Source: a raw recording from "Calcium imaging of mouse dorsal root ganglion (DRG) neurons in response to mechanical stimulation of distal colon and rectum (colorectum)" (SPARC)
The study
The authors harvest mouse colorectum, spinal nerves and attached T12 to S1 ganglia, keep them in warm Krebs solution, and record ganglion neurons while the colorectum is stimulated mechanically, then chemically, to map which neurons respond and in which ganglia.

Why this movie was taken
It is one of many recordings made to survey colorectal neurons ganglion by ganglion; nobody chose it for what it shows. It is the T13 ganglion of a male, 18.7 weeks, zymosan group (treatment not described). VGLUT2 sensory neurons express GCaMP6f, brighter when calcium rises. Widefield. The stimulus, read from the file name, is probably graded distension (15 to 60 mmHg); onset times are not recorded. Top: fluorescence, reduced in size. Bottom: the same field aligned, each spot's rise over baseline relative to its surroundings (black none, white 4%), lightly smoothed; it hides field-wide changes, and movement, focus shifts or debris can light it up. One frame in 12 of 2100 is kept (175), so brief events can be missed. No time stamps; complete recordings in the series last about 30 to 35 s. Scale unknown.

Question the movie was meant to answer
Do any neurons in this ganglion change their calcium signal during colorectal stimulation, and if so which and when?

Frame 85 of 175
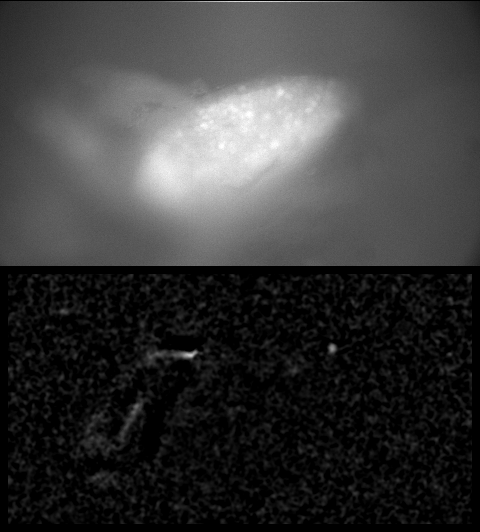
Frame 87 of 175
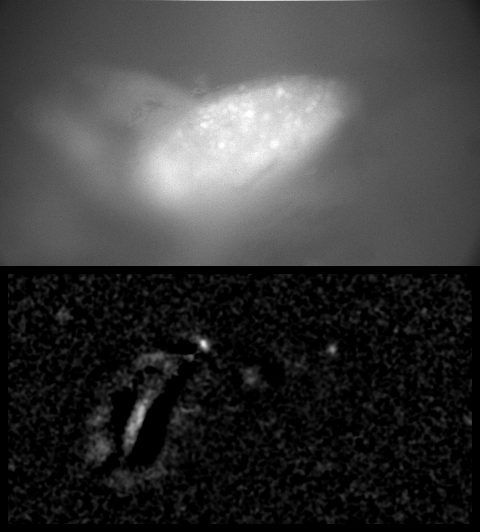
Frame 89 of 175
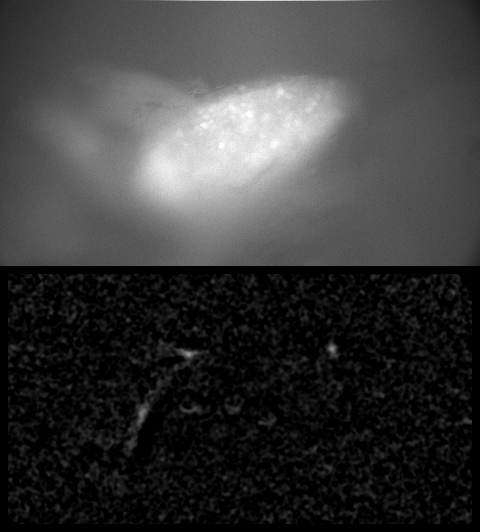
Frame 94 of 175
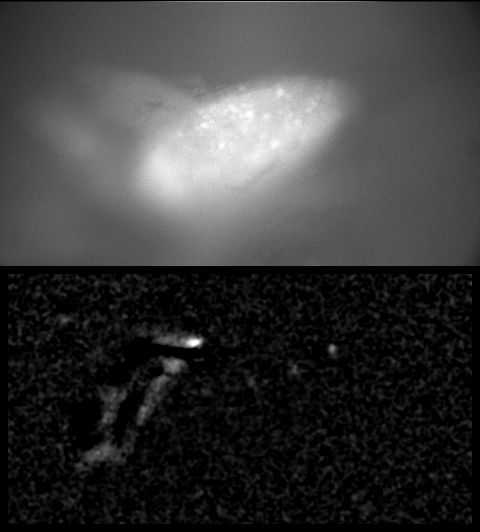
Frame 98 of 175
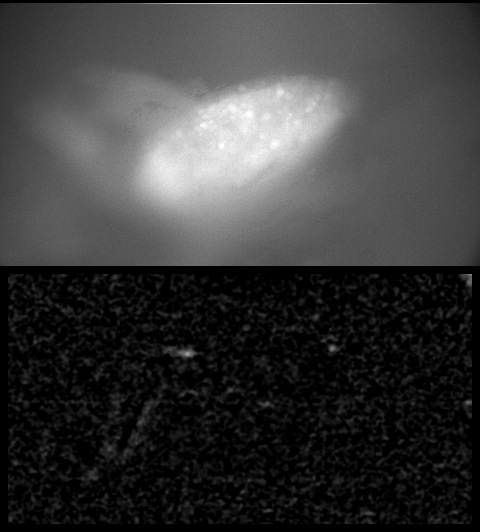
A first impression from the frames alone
One far-end neuron probably takes up calcium slowly, late in the second pull, and stays raised after the pull is released. Seen: a compact round spot is barely visible at 75, clear at 80 and 85, still present at 87-90 after the ganglion returns to rest, present at 94-95, smaller at 98-100 and almost gone by 105-106. It has no dark partner and keeps its place while the nerve-side border swings both ways. It is absent at rest at 53-60 and again at 155-175, so return to the resting focus does not by itself produce it. Established: repeated spikes load calcium into a soma faster than it is cleared. Inference: an ongoing or late-starting spike train, because the rise lags the second pull by over ten kept frames and outlasts its release. Delayed recruitment by a colorectal contraction set off by distension is an alternative to spontaneous firing.

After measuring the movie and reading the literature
One gut-ganglion neuron brightens slowly, off stimulus schedule
In a mouse ganglion attached to the colon, one nerve cell slowly brightens and fades over many seconds instead of following the stretches of the gut, and the same cell does so again in a second recording with a different stimulus; why it does so is untested.

Neurons that sense gut stretch should brighten during a pull and dim on release. The first reader picked out one cell in a T13 ganglion that does neither on time.

The cell is real, on the evidence of one soma in two of two movies of its plane. A faint soma at the far upper rim brightens by about 2.8% and is above half-height for frames 76-105. It is not made by our processing: single frames with no registration and no averaging show it, with 19 of 19 frames at 80-98 above anything in frames 1-60. The recordings keep one frame in twelve, so its shape within a second is unknown.

The deposited movie is already motion-corrected, and its black border reveals four growing pulls, which match the paper's pressure steps (inference). The rise begins late in pull 2, peaks after release and decays through the stronger pull 3. A dust ring overlies the soma, so I compared rest periods: 0.1, 0.0, +2.86, then -0.05% at the end, the spot being the brightest point in the ganglion. The deeper plane, with the same dust and pulls, shows nothing, and six neighbouring spots are flat. Dust does distort frames about 100-150. A diffuse decline near the same camera position in an unrelated L5 movie looks different, but is a reason for some caution.

The reader missed a weaker second rise at 121-126 and a small bump at 63-68, and the recurrence in the shear movie, where the same soma rises 2-3% and stays up after tissue returns to rest.

Cause is untested. Against a driven response: no rise to pull 1, decay through pull 3, and other somata active before tissue moves in the shear movie. Against spontaneity: the cell is quiet before the first stimulus in both movies, each main rise follows an onset within about 15 frames (chance of that in both, 0.12), and another soma rises with it in shear. I lean to an ongoing bout (50%) over delayed recruitment (30%). For comparison, three of three L6 somata measured rise with strong pulls and fall on release.

The source paper sorts cells only by evoked response, and its 3%-in-200-ms rule would probably skip so slow a rise. Spontaneous soma calcium activity in inflamed animals is published for lumbar ganglia (PMC11017743). What is left is a single cell in T13; unstimulated recording with nerve block and a pressure trace would decide it.

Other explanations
1. Delayed recruitment, for example by a contraction set off by the stimulus: about 30%. For: lag in 2 of 2 movies, another soma rising with it in shear, muscular afferents respond to contraction (PMC6288476). Against: no rise to pull 1, decay through pull 3. Untested.

2. Directly driven distension afferent: about 5%. Against: in L6, raw traces of 3 of 3 measured somata rise with the strong pulls and drop on release (one to pulls 3 and 4, two to pull 4 only); this cell falls during pull 3 and is near baseline at the end of pull 4.

3. Dust or optics: about 3%. Against: main event is maximal near zero displacement, and Lyr2_2 with the same dust and pulls gives -0.09%. For: the dust ring sits on the spot, and the L5 movie shows a diffuse change near the same camera position (333,88); that one only declines from +1.2 to about -0.6% from the start and is not compact.

4. Local focus change: about 4%. Against: neighbours flat. For: spot trace correlates -0.33 with sharpness and +0.33 with displacement, partly because both drift and the late dust effect.

5. Non-spike or neighbour-coupled calcium: about 8%, untestable here.

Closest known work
Nearest opened: PMC11017743 (passages), spontaneous GCaMP6s transients in L4 DRG somata in vivo in inflammatory pain, silenced by lidocaine. Same: soma calcium bouts without applied stimulus. Differs: skin/joint inflammation, long recordings, nerve-block control. Left as new: only that 1 soma in a T13 ganglion attached to the colon does something similar-looking, cause untested.
PMC7991386 (opened, source): evoked classes only.
PMC6513768 (opened): same preparation L5-S1, classes by stimulus; no ongoing activity in passages read.
PMC6288476 (opened, passages): review; contraction-activated afferents, silent afferents after zymosan.
PMC3791392 (opened, passages): ongoing discharge in colonic afferent endings under maintained stretch; endings, not somata.
PMC6625980 (abstract only): DRG imaging in awake mice.

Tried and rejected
A check failed on an old library argument; replaced by windowed cross-correlation with a known-shift test. Dust, focus and step-coded distension rejected as main explanations, as above. Not counted: the shear bump at 104-114 (119 far pixels higher), the shear window 61-67 (19 higher), and signals at (256,153) and (314,148) that only decay from frame 1. Withdrawn from the first draft: 'L6 cells follow each step promptly' (3 somata measured, none follows all four steps), 'no comparable signal in L5' without mention of the diffuse decline, and the 60/25 split between spontaneous and delayed.

